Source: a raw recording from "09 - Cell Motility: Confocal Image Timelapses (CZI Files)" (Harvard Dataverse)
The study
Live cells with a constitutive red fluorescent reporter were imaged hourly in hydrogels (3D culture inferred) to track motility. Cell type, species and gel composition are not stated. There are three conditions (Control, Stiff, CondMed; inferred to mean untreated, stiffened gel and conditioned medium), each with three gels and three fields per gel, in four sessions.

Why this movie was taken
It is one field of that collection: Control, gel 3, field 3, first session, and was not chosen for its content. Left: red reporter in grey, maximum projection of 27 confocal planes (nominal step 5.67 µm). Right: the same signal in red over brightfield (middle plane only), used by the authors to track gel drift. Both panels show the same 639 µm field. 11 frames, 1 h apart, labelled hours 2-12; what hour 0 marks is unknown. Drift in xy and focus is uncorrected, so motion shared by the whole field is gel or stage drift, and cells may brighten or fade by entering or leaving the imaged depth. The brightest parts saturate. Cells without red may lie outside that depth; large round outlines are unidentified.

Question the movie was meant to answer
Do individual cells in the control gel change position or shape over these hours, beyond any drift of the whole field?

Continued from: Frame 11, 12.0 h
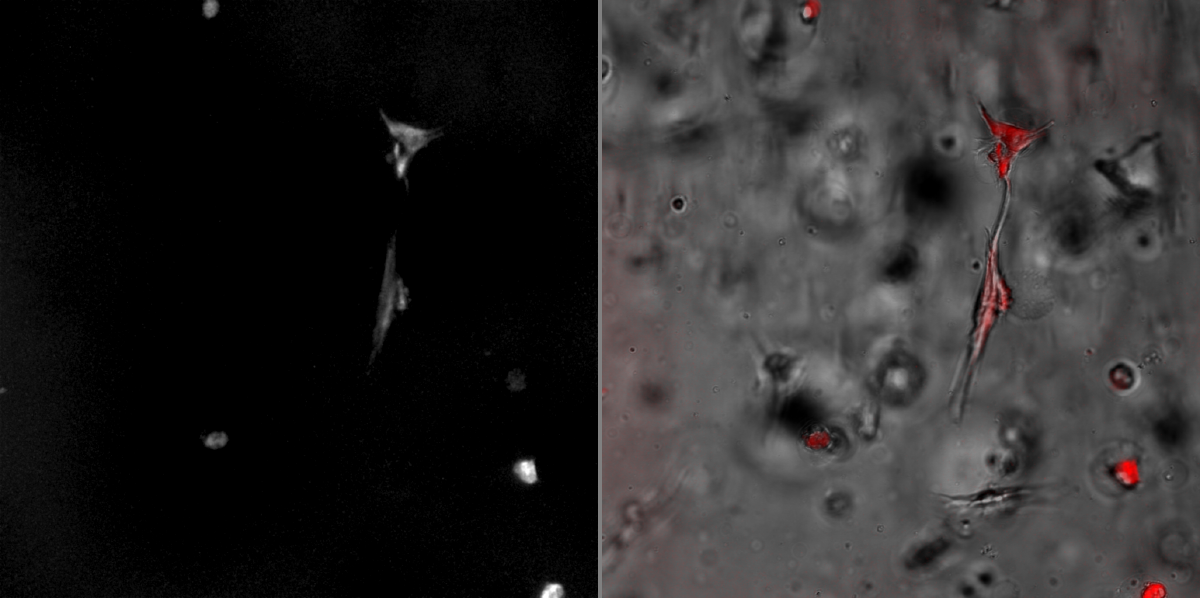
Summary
Spread, probably fibroblast-like cells held by a 3D gel kept their places while reshaping their edges. In other gels, travel requires forward protrusion, rear release and room in the mesh; here, protrusion without travel suggests firm anchorage or confinement, though neither was measured. From 2 to 12 h the labelled bodies shared about 8 µm of drift. The branched cell, its strand to the spindle and the spindle's long tail persisted.

The largest reshaping was in the unlabelled branched cell right of the pair. It lost a thin process by 4 h, drew in its left arm by about 13 µm between 6 and 12 h, and bore a process of about 45 µm at 12 h. The branched reporter-positive cell added a second right-hand process, clearest at 9-10 h. The spindle's knob joined a small patch above it by 4 h, then lengthened and flattened against the flank. A rounded cell's lobe at 10 h was drawn in by 12 h, and the saturated cell at lower right changed from a crescent to a compact block. The unlabelled elongated cell's apparent probing remains confounded by focus, as its tip often changed in step with the field's small hourly shifts.

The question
Partly. The cells change shape beyond drift, but no labelled cell clearly moves its whole body: the branched cell, spindle and bright rounded cells stay within about 2-3 µm of their places once drift is removed. The 2 and 12 h frames show this best; the 10-12 h frames show the new long process and the transient lobe.

One unlabelled dark body left of the strand is the best candidate for movement. It shifts about 17 µm at 9 h and another 9 µm at 12 h, ending roughly 35 µm from its start, nearer the strand and lower. It is too defocused to identify as a cell. Hourly projections could miss brief excursions or travel in depth.

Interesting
1. The unlabelled branched cell exchanges one process for another without moving, and the new one follows the path of the one it lost. It may re-use a track or refill a thin thread. Confidence is high for the change and moderate for true extension, because only one brightfield plane shows it. Brightfield stacks every few minutes with a membrane label would test this.

2. Reporter reaches about 15 µm farther down the spindle's existing tail, mostly by 7 h, while the thick labelled end later tapers. Cytoplasm may be thinning out into the tail. The knob is brighter than the spindle and separated from it by a dim gap, so it may be a small attached cell. Confidence is moderate for the changes and low for the causes. Membrane and cytoplasmic labels in 3D would help.

3. The rounded cell right of the spindle's tail steadily loses about half its reporter signal between 2 and 12 h, although its brightfield outline persists and other rounded cells keep or gain signal, which argues against general bleaching. Leakage through a damaged membrane is possible, as is a depth change. Confidence is moderate for dimming and low for damage; a viability dye and unsaturated stacks would distinguish these.

